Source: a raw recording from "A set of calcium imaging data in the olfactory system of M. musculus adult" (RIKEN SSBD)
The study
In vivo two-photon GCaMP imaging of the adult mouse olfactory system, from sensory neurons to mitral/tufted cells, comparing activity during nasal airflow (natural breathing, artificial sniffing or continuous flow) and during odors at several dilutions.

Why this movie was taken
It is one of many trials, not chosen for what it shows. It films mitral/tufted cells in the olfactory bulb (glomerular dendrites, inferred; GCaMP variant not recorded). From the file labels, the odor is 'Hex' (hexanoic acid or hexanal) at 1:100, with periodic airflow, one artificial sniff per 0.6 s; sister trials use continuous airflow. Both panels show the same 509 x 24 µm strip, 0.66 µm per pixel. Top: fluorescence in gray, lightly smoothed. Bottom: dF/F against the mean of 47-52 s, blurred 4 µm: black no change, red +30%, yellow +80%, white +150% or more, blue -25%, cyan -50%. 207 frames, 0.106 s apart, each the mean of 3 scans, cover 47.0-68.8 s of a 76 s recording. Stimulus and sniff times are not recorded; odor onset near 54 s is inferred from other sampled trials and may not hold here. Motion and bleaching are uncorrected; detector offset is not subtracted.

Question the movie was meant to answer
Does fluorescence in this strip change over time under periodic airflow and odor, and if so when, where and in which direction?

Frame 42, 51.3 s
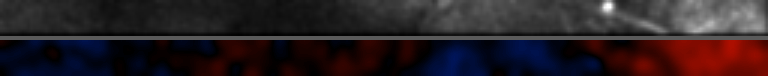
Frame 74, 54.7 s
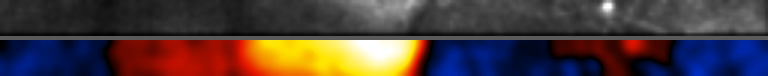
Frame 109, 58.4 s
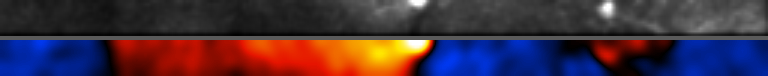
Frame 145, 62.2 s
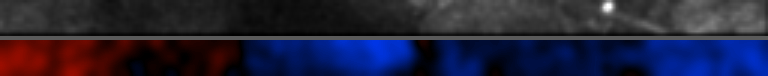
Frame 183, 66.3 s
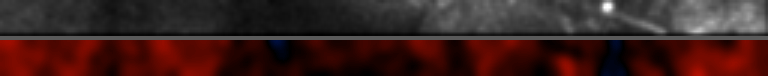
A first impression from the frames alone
Post-odor depression follows the first-volley map, not the last-volley map. Seen: at 54.7 s a sharp step separates the weakly driven territory (about +35%) from the adjacent sub-zone of the strong territory (about +80%). By 60.0 s that step has almost vanished: both are at a similar level, and the clearest step now lies inside the strong territory. Yet the depression at 61.9-63.7 s restores the original border. The sub-zone stays low for seconds, while the neighbour, equally active just before offset, is back at or above its mean by 61.9 s. Inference: the lasting depression depends on initial or cumulative drive, or on receptor/glomerulus identity, rather than on the calcium level just before offset. That weakens simple calcium-dependent afterhyperpolarization and fits adapted or presynaptically depressed sensory input, which would also explain the sub-zone's shrinking volleys.

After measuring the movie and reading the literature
One glomerulus stays depressed seconds after odor
In all four trials at one site, the mouse olfactory glomerulus most strongly driven by an odor stayed dim for about four seconds afterwards while its less driven neighbour dipped as deep but recovered within about a second; why is untested, and the claimed equal activity of the two just before offset depends on an uncorrected detector offset.

What could not be tested comes first. There is no sensory-terminal recording, blank, second odor or second dilution here, so cause and generality are open. All four trials film one pair of neighbouring glomerular territories.

The first reader saw the step between a dim part of the strong territory (A) and its weaker neighbour (B) almost vanish by the last volley, while only A stayed depressed, and concluded that depression follows initial drive. The displayed values match that description. The near-equality is fragile, however. One frame later A leads again, and its cycle mean is larger. The displayed dF/F also keeps an offset about twice A1's own baseline. With it removed, the last volleys are 1.74 in A1 and 1.03 in B, and the border stays in place in 4 of 4 trials. The 'sub-zone' behaves as one unit with the bright part of A (r at least 0.997). So the final map and the depression map share their layout; a real but partial shrinkage of the step remains in both periodic trials. Gray black as true offset is an assumption.

What survives concerns duration. In 4 of 4 trials A half-recovers 3.5-4.4 s after crossing baseline, B in 0.85-1.06 s, although B's dip is at least as deep. A's depth stays constant while its last volleys average 1.55-2.58 across trials. This speaks against depth scaling with late calcium, as the reader proposed, but equally against scaling with the integral, and a floor gives the same result. First-volley size barely varies, so it is not shown to be the cause. Against independence from drive, the late tail of recovery is slower in both continuous-flow trials, where late volleys are larger.

In 2 of 2 periodic trials A's sniff-locked signal falls about threefold early in the depression, below every baseline window, while C and B do not fall then. Adapted sensory input would lower both signals (inferred). Yet sniff following begins to return before resting level does, and B's sniff signal declines later in movie 28, so lasting local inhibition or an intrinsic afterpotential remain possible.

Averaging, blur, motion and bleaching cannot plausibly make sharp-edged, recovering, opposite changes. The nearest opened paper, PMC4585128, reports reduced glomerular responses after prolonged odor through peripheral adaptation; a brief post-odor drop with loss of airflow following is what is left. The probable source paper (Iwata et al. 2017, known from a reference) could not be read.

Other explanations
1. Glomerulus-specific lasting inhibition (intraglomerular, presynaptic or granule): about 0.28. For: tonic level and sniff following both fall. Against: suppression of L and C ends within about one to two cycles of offset, so a separate local process is needed.

2. Intrinsic afterhyperpolarization or calcium/indicator undershoot in A's dendrites, floor-limited: about 0.22. For: only the most driven unit shows it; the slower tail after larger late volleys fits calcium dependence; a floor hides depth scaling. Against: depth and half-recovery unchanged with up to 1.7-fold change in late peaks.

3. Residual odor acting on A's receptor: about 0.05. Not excluded; odor concentration was not recorded.

4. Separate question: the first-versus-last-volley map contrast is mainly a display effect, about 0.8. The unsubtracted offset and sampling phase produce the near-equality. True offset was not measured; gray black is its estimate. A partial shrinkage is real in periodic trials.

5. Motion, bleaching, excerpting or averaging producing the depression: below 0.03. Three-scan averaging and 4 um blur cannot make seconds-long opposite changes with sharp recovering borders.

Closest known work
NEAREST: PMC4585128 (opened, passages). Mouse glomeruli imaged with GCaMP2 respond less for minutes after 30 s odor while responses to olfactory nerve stimulation persist, pointing to peripheral adaptation. Same: glomerular aftereffect attributed to reduced input. Left as new: a seconds-long drop below resting level with loss of airflow-locked signal after about 6 s of odor, in one glomerulus and not its neighbour.

PMC8059884 (opened, passages): below-baseline MT calcium is nearly always accompanied by glutamate suppression, with OSN adaptation among proposed causes. Differs: suppression measured from odor onset to 0.5 s after offset.

PMC13116878 (opened, passages): basal glomerular activity depends partly on airflow-evoked OSN spiking. Differs: no post-odor depression in the passages.

PMC6597857 (opened, passages): inhalation-linked suppression in MTCs, including clean air; no lasting post-odor effect in the passages.

PMC3578271 (opened, passages): odor-inhibited glomerular neuropil; comparable to L and C, not A.

PMC3610170 (opened, passages): MTC imaging; passages show no post-odor depression.

PMC5960692 (opened, passages): fly post-odor calcium patterns differ from odor patterns; different animal.

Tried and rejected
Column regressions, movie 28: across A+B the undershoot correlates with first peak -0.95, integral -0.95, last mean -0.89, last peak -0.82; within A all -0.96 to -0.99; within B weak or opposite. They cannot separate first-volley from cumulative drive, and neighbouring columns are not independent. Strength of drive as sole predictor is also awkward because B's brief dip is as deep as A's.

The earlier reading that A's airflow signal recovers above baseline was dropped as a general claim: late A windows exceed the baseline range clearly in movie 27 but only slightly in movie 28. In movie 28 B's sniff signal falls below its baseline range late (0.016-0.054 against 0.051-0.092), so reduced sniff following is not unique to A at all times; in movie 27 B's last window dips to 0.040.

Motion: about 2-3 px, rejected. Searches for post-odor depression or afterimages returned no match; only open papers were searchable.

